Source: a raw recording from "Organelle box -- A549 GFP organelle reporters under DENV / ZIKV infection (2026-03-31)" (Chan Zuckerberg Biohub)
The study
Live A549 human lung adenocarcinoma cells, each well carrying one GFP-tagged organelle marker, were imaged in 3D every 6 h on a spinning-disk confocal in two uninfected wells, one dengue-infected well and one Zika-infected well.

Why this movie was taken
It is one field of nine from the dengue well (C1) with this marker, part of a collection for comparing organelles across infection conditions; it was not chosen for what it shows. Left: GFP-tagged SEC61B, a marker for the endoplasmic reticulum, as a maximum projection that may not span the cells' whole depth, shown with gamma 0.7 and fixed contrast; the brightest parts can saturate. Right: label-free phase of the same field, one plane, reconstructed from brightfield. Only 4 frames, at 0, 6, 12 and 18 h after the first; filming began a few hours after virus was added (exact delay and dose not given). 0.352 µm per pixel. No channel reports which cells are infected. Cells can move, divide or detach unseen between frames. Bleaching, drift and focus are not corrected, and fields of one well may overlap and are not independent replicates.

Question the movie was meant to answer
Do the distribution and brightness of the ER marker, and the shape and number of cells, change over 18 h in a dengue-exposed well, and how does this compare with the uninfected and Zika wells?

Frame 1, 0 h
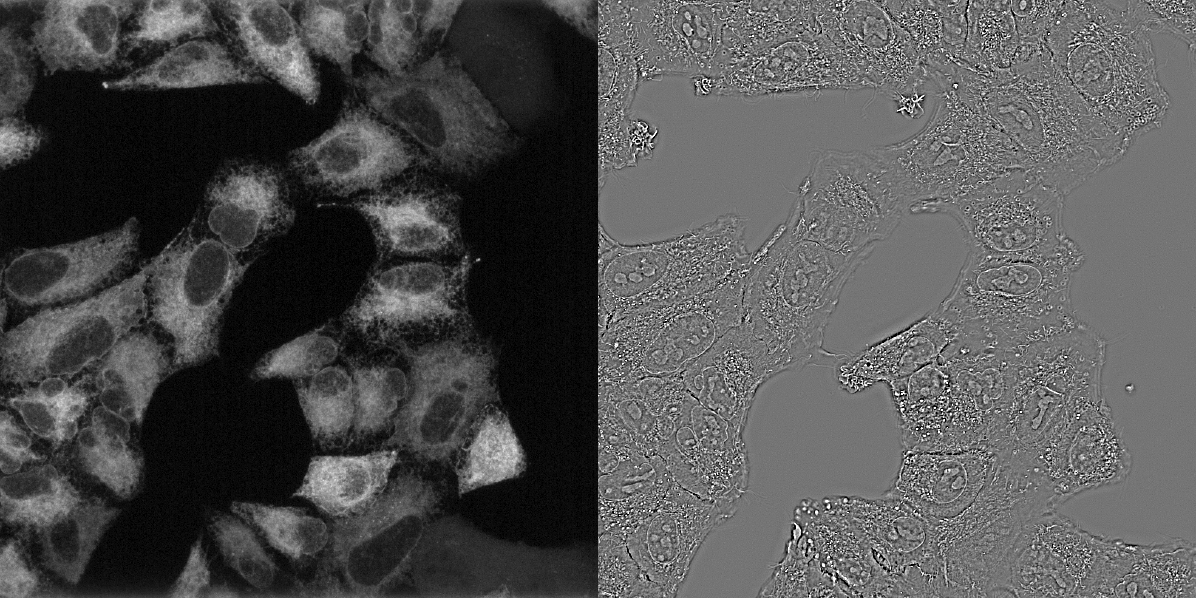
These A549 cells carry GFP on SEC61B, a small tail-anchored subunit of the Sec61 channel, through which ribosomes thread new secretory and membrane proteins into the ER. The ER is one continuous membrane system: nuclear envelope, dense sheets and stacked membrane around the nucleus, and a tubule network reaching the cell edge. Dengue depends on it. In other work, the viral polyprotein is made and inserted at ER membranes, the genome replicates in vesicles invaginated from them, and new virions bud into the lumen. The experiment asks whether this remodels the ER or costs cells over 18 h.

At this first time point, already hours after virus addition, the ER looks much as it does in the uninfected wells. SEC61B outlines the nuclei, fills the perinuclear cytoplasm and frays into fine tubules at many margins. Several nuclei are already lobed, some with ER piled on one side, but uninfected cells of this cancer line also have lobed nuclei, so this is not evidence of infection. Marker level varies greatly; a few spread cells are barely labelled, probably reflecting uneven expression. The cells form flat, connected islands with open space to grow into, and phase shows clear nucleoli. A couple of compact, rough bodies may be dying cells or debris. Nothing here identifies infected cells.

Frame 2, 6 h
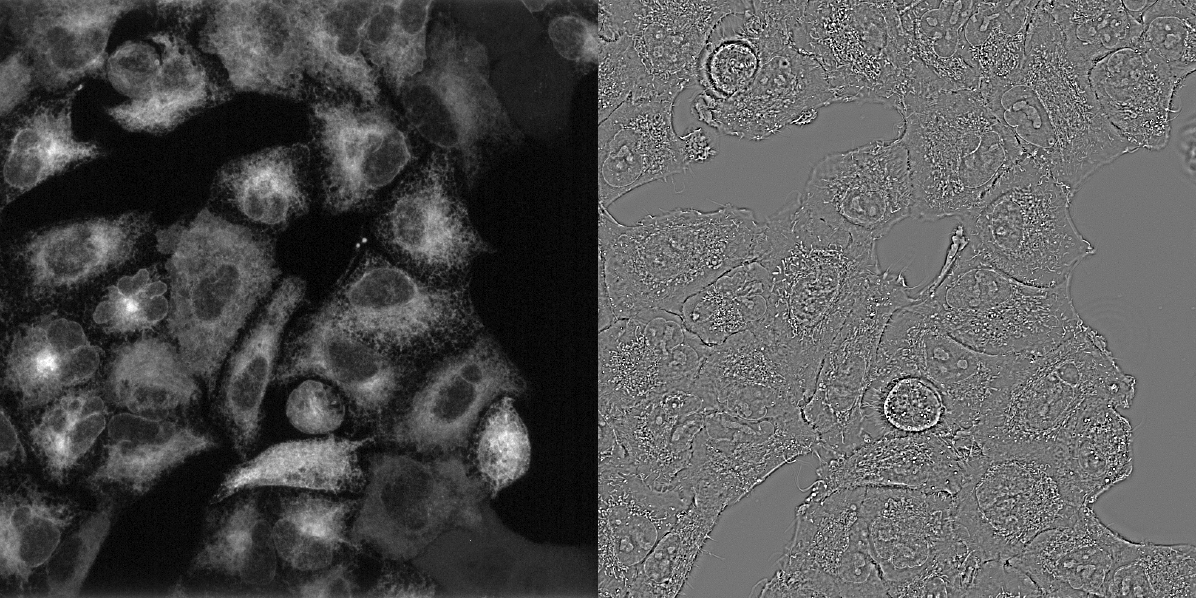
A few cells have now gathered their ER into a compact focus beside the nucleus. In the clearest, SEC61B forms a bright focus surrounded by nuclear lobes like petals, each with its own envelope outline, while a thinner network still reaches outward. In other work, Zika reorganizes the ER into one large compartment beside the nucleus, close to the centrosome, and the nucleus next to it bends into a bean shape; dengue forms a similar compartment more slowly (PMC8699624). Early dengue remodelling is therefore a plausible reading. It is not yet secure, because a milder central ER focus also appears in an uninfected cell at this hour, and nothing reports infection. The lobes themselves are weak evidence, since lobed nuclei were present at 0 h and occur in uninfected cells; failed mitosis could have made them earlier.

Other cells keep smooth nuclei and a spread ER, so the response is uneven. The sheet is still growing: cells have moved and spread into much of the gaps. Two cells are rounded; one, lying alone between spread neighbours, has streaky ER and no obvious nucleus, which could mean mitosis or early death.

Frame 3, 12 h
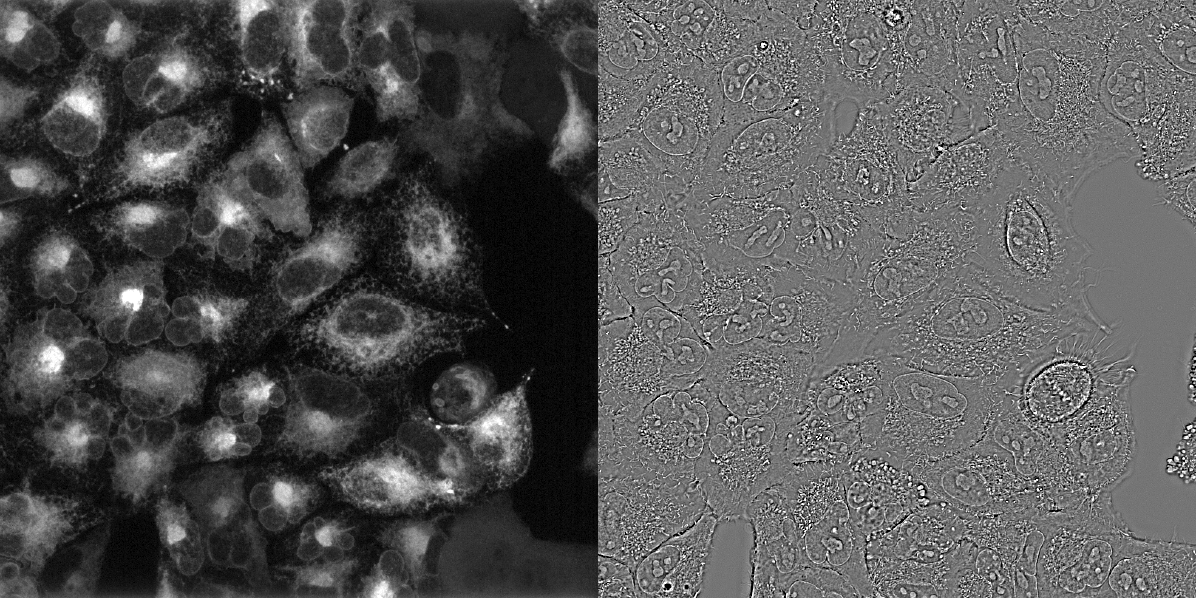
Gathering of the ER beside the nucleus has gone from a few cells to most cells on the crowded side of the field. SEC61B now forms dense, sometimes saturated masses that sit in nuclear notches or between lobes, while the outer network in many of these cells looks thin. Bright SEC61B patches have about doubled since 6 h, from 12 to 26. The average brightness of labelled area has not risen, which suits membrane being concentrated more than an overall gain, although saturation limits that reading. The two uninfected fields examined at this hour keep a looser, lacy perinuclear ER with almost no such patches, even where cells are packed. Crowding, failed mitosis or marker accumulation alone are therefore weaker explanations. Dengue replication membranes, or ER stress caused by infection, fit better: in other work both dengue and Zika concentrate ER in perinuclear replication compartments (PMC10754076). Whether the masses press into the nucleus or settle into existing notches is not clear.

The response is still uneven: some cells near the open edge keep oval nuclei and a spread, lacy ER. Most affected cells remain attached with visible nucleoli, and the sheet has closed most gaps, so remodelling precedes any obvious cell loss. One rounded cell has a central bar in phase, with ER pushed to its rim, suggesting a metaphase plate and continued division.

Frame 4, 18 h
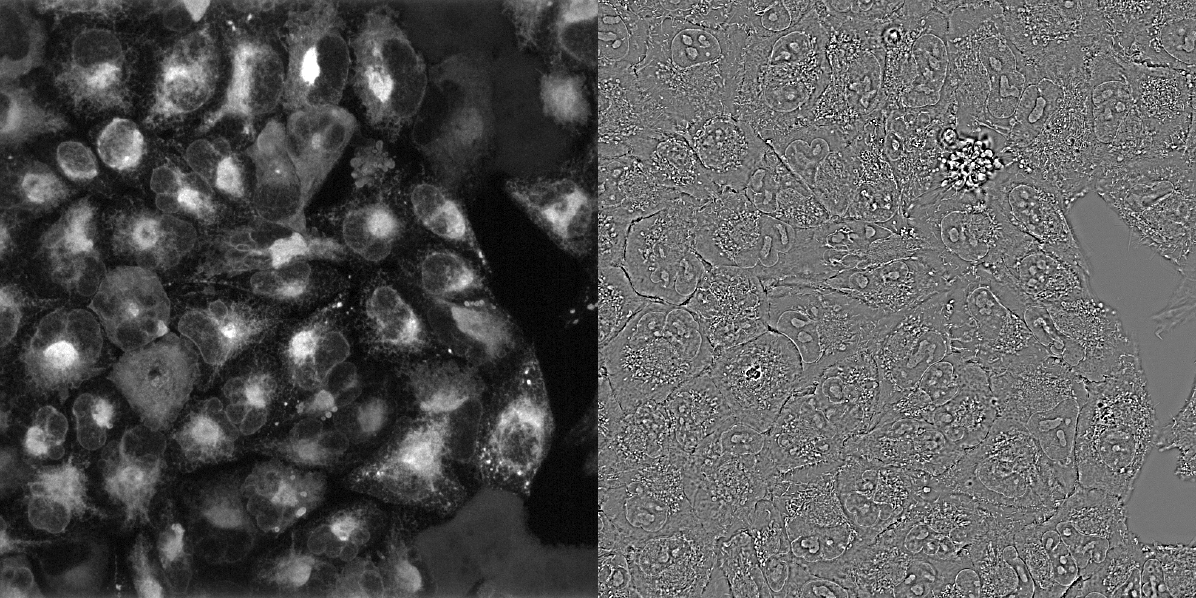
The juxtanuclear ER response has now reached the open edge, while across the field as a whole it has levelled off. At 12 h two prominent edge cells had oval nuclei and a lacy ER. Several cells there now hold a compact SEC61B mass against an indented nucleus, although identities are uncertain after 6 h of movement. Bright SEC61B patches number 25, against 26 at 12 h, so most of the gathering happened earlier. Edge cells border free space, and an uninfected field grown almost as closed by this hour still has a lacy ER without masses, so crowding is an unlikely cause. Another dengue field from this well and the Zika field examined do show masses. A spreading or asynchronous infection fits best, though no cell here is known to be infected.

The ER periphery is changing too. Two neighbouring edge cells keep a spread network but now carry bright SEC61B puncta toward their margins, and a few cells contain small ring-like bodies, which also occur in the Zika field. These could be ER fragments, whorls or vesicles, and are too coarse to identify as viral replication vesicles.

One cell has broken into a grape-like cluster with weak SEC61B, probably apoptosis. The rounded cell is gone from its place, and whether it divided or detached is unknown. The sheet remains nearly continuous, so ER reorganization still far outpaces visible cell loss.

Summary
SEC61B marks the ER, where secretory and membrane proteins enter the membrane system and where, in other work, dengue makes its polyprotein, replicates and buds. At 0 h, already hours after virus addition, the ER of most cells spread from the nuclear envelope into a lacy periphery, much as in uninfected wells, though some nuclei were already lobed. By 6 h a few cells had gathered ER beside or between nuclear lobes. By 12 h most cells on the crowded side held dense juxtanuclear masses; by 18 h several edge cells did too, but the field-wide count of bright patches had levelled off (12, 26 and 25 at 6, 12 and 18 h). The masses probably form near the centrosome, by gathering existing membrane, adding new membrane or both; neither centrosomes nor microtubules were labelled. Meanwhile the cells closed most of the open space and stayed attached, with visible nucleoli. One cell had fragmented by 18 h, probably by apoptosis. ER reorganization therefore preceded any widespread cell loss.

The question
Largely answered for ER distribution, with limits. Spread networks at 0 h give way to scattered foci at 6 h and widespread juxtanuclear masses at 12 and 18 h. The brightest 5% of the labelled area holds about 15% of the signal at 0 h and 20% at 12 and 18 h, while average brightness of labelled area does not rise. This suggests redistribution, but saturation and projection prevent measuring ER or SEC61B per cell. Cells in the field rise from roughly 37 to 60 by eye, through division, migration or both, with little visible death.

Two uninfected fields, one per well, keep a lacy ER: that share stays at 13–14% and masses are absent, although cells also crowd and many nuclei are lobed. Two other dengue fields gather ER on a similar schedule. One Zika field also forms masses, fewer and smaller, with more ring-like bodies, coarse ER and fragmented cells. The change therefore goes with virus exposure and is not explained by marker, time or crowding alone. With one well per virus, few fields and no infection reporter, it cannot be assigned to infected cells, and dengue–Zika differences remain tentative.

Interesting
1. Nuclear lobes surround the ER masses like petals (6–18 h). Lobed nuclei also occur in uninfected cells, so masses may settle into existing notches; yet Zika compartments bend nuclei in other work (PMC8699624). How membrane gathers is disputed: microtubules were needed in Zika- and West Nile-infected A549 cells (PMC13288479), but movement of Zika compartments in HeLa cells did not depend on them (PMC10754076). Image DNA, lamin, centrosomes and viral NS3 or dsRNA every few minutes, with and without nocodazole.

2. Weakly labelled cells, and a few evenly labelled ones among affected neighbours at 18 h, lack compact masses. They may be uninfected, at another infection stage, or express too little marker to show one. Moderately confident in the difference, not the cause. Compare marker level with viral antigen per cell, and check untagged cells using calnexin.

3. At 18 h one juxtanuclear mass encloses a dark centre, and two edge cells carry peripheral puncta. The ring resembles the doughnut-shaped compartments of Zika and dengue, which in Zika have microtubules at their core (PMC8699624), though dengue's matured only by 48 h there. The puncta could be ER whorls or ER-phagy. Low confidence, from few cells. Test with Golgi, centrosome, LC3 and dsRNA labels plus correlative electron microscopy.

